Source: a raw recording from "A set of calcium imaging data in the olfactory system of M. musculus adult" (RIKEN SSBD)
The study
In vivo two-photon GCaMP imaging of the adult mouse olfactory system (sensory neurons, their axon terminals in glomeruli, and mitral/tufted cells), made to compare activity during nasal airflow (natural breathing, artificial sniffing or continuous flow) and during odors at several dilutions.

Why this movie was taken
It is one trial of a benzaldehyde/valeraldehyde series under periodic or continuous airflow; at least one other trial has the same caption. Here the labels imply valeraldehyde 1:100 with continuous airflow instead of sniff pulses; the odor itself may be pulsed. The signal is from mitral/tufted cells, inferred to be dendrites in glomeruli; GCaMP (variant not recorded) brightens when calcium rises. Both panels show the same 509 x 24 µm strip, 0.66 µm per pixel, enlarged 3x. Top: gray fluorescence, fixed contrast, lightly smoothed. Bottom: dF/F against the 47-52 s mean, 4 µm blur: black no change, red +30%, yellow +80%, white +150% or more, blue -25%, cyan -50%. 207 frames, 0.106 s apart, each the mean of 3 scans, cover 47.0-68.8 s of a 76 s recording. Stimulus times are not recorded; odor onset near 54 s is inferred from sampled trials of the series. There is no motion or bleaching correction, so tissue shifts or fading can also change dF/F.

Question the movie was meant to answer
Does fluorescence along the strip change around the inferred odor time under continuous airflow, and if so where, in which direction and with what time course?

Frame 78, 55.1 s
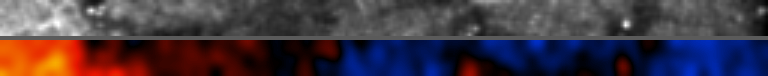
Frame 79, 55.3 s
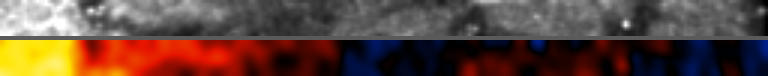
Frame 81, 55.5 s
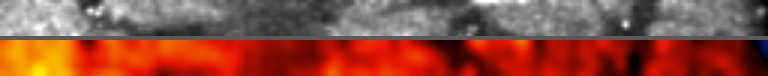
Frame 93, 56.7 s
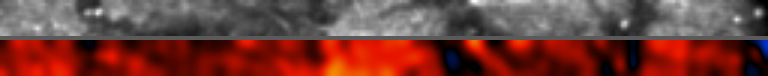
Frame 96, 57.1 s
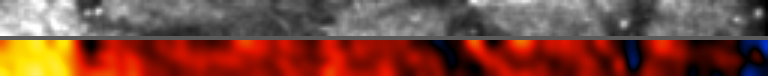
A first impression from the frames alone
A 1.7 Hz burst rhythm under nominally continuous airflow exists only during the odor response. Seen: the mitral/tufted dendrites of the end tuft give ten calcium peaks about 0.6 s apart from 55.3 to 60.7 s. They show no such cycle before 55.1 s, and the burst due near 61.1 s is missing. Continuous flow should remove sniff pacing, so something else sets the beat. Inference: pulsed odor is simplest. Alternatives are a flow that becomes pulsed only while the odor valve is open, weak residual breathing visible only when odor is present, or a glomerular burst generator (external tufted cells) released by odor.

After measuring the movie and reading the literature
Odor bursts follow an external 0.6-second clock
In four of four trials from what appears to be one imaged strip of mouse olfactory bulb under nominally continuous airflow, nerve-cell dendrites pulsed every 0.60 s only during the odor period, with a timing so regular and so close to the rig's artificial sniff that pulsed stimulus delivery is the likely cause, although no stimulus log was available to prove it.

What sets a beat in mitral/tufted dendrites when the nose should receive steady air? Three deciding tests cannot be run here: aligning to stimulus logs, changing the pulse rate, and giving constant odor in constant flow. The timing is measured; the cause is inferred.

The observation holds. The left-end tuft gives ten peaks from 55.31 to 60.65 s, with 99% of 0.8-4.5 Hz power around 1.66 Hz. Across six regions and four continuous-airflow trials, the rhythm exceeds the off-frequency maximum in 0 of 24 cases before odor, 24 of 24 during and 3 of 24 after, those three being tiny. In the two periodic-airflow trials it does so in 12 of 12 in every period. A resting rhythm below about 0.06-0.08 dF/F would be missed. Motion, repeated frames and saturation do not explain it. Averaging three scans prevents a direct aliasing test, and the excerpt covers 47.0-68.8 s only. All six movies appear to show one strip, so these are repeat trials.

The timing points to the apparatus. Peaks three to nine have a period of 0.601-0.602 s with 5-12 ms jitter in four of four continuous trials, against 0.598-0.599 s for the imposed sniff at rest. The 3 ms excess in this movie is about 2.4 standard errors; peak shape may bias it. Onset precedes the clock tick by 0.142 and 0.153 s in two valeraldehyde trials that began 0.47 s apart. Benzaldehyde is less tidy: offsets are 0.171 and 0.208 s, and the tenth peak is 0.13-0.14 s late in both trials, perhaps a response to the end of the train. A breathing animal or bulbar pacemaker is unlikely to match the rig's period in every trial. I put external pacing at 96%.

Whether odor or airflow carries the pulses is open. With valeraldehyde, five of six regions oscillate less in continuous than in periodic flow, one of them five-fold less, which favours pulsed odor in steady flow. But one region does the opposite, and with benzaldehyde three of six are as strong or stronger and one is equal. Dips before the response also hint at a flow disturbance. Mainly pulsed odor gets 60%.

The record already says the odor may be pulsed. The probable paper, Iwata et al. 2017, could not be opened. The nearest paper opened, PMC9145232, shows mitral/tufted cells following odor pulses under constant airflow; PMC3027679 reports no slow rhythm with continuous clean air. What remains is a calcium-imaging example of ordinary stimulus entrainment.

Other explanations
1. Airflow becomes pulsed, or strongly rippled, only with the odor valve (about 35%, also external pacing). For: same 0.6 s period; dips before the response in several ROIs (E -0.16 to -0.31 across four trials); near in-phase pulsing under benzaldehyde, 3-42 degrees for all ROIs in 136/137; C, D and E as strong as in periodic flow with benzaldehyde. Against: weak E under continuous valeraldehyde in 2 of 2 trials, and different benzaldehyde phases in the two flows (B 95 degrees periodic, 3-4 continuous). Odor and flow pulses together are possible.
2. Residual breathing revealed by odor (about 2%). For: a rhythm below about 0.06-0.08 dF/F at rest is undetectable; 3 of 24 post-odor ROIs slightly exceed their limit. Against: 5-12 ms jitter, near-rig period in 4 of 4 trials, onset locking.
3. Odor-released bulbar burst generator such as external tufted cells (about 1%). For: such bursting is established knowledge. Against: the same period for both odors, all four trials and the imposed sniff, and an abrupt stop.
4. Artefact, aliasing or motion (<1%). Against: tiny 1.664 Hz motion, weak vessel signal, ROI-specific phases.

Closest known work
Nearest: PMC9145232 (passages opened). Same: mitral/tufted cells follow pulsed odor (2-20 Hz) while blank valves hold airflow constant. Differs: electrophysiology, freely breathing mice. Nothing conceptually new is left here beyond a calcium example at 1.7 Hz.
PMC3027679 (passages opened). Same: continuous nasal air evokes no slow rhythm, pulsed deodorized air does. Differs: rat LFP/units; the continuous-flow test used clean air.
PMC6597857 (passages opened). Artificial inhalation with two-photon imaging; activity is inhalation-linked. Differs: single inhalations at 0.25 Hz.
PMC7378796 (passages opened). Sniff-locking in GCaMP6f signals. Differs: no continuous-flow condition in the passages read.
PMC8127944 (not opened, search abstract only). Plume dynamics and mitral/tufted activity.

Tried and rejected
- Motion, repeated frames, saturation: do not explain the rhythm.
- Hidden resting rhythm: 0 of 24 pre-odor ROIs above the off-frequency maximum; whole-window best-fit frequencies wander, 1.27, 1.72, 2.14, 1.30 Hz. Near-1.6 Hz spectral peaks in 136 (pre) and 137 (post) are at noise amplitude.
- 36-39 ms jitter in 136/137: falls to 9-12 ms without the late tenth peak.
- Claim that glomerulus E settles odor against flow: weakened, because D with valeraldehyde and C, D, E with benzaldehyde do not follow it.
- Source-paper searches failed; the last search was refused for lack of allowance.

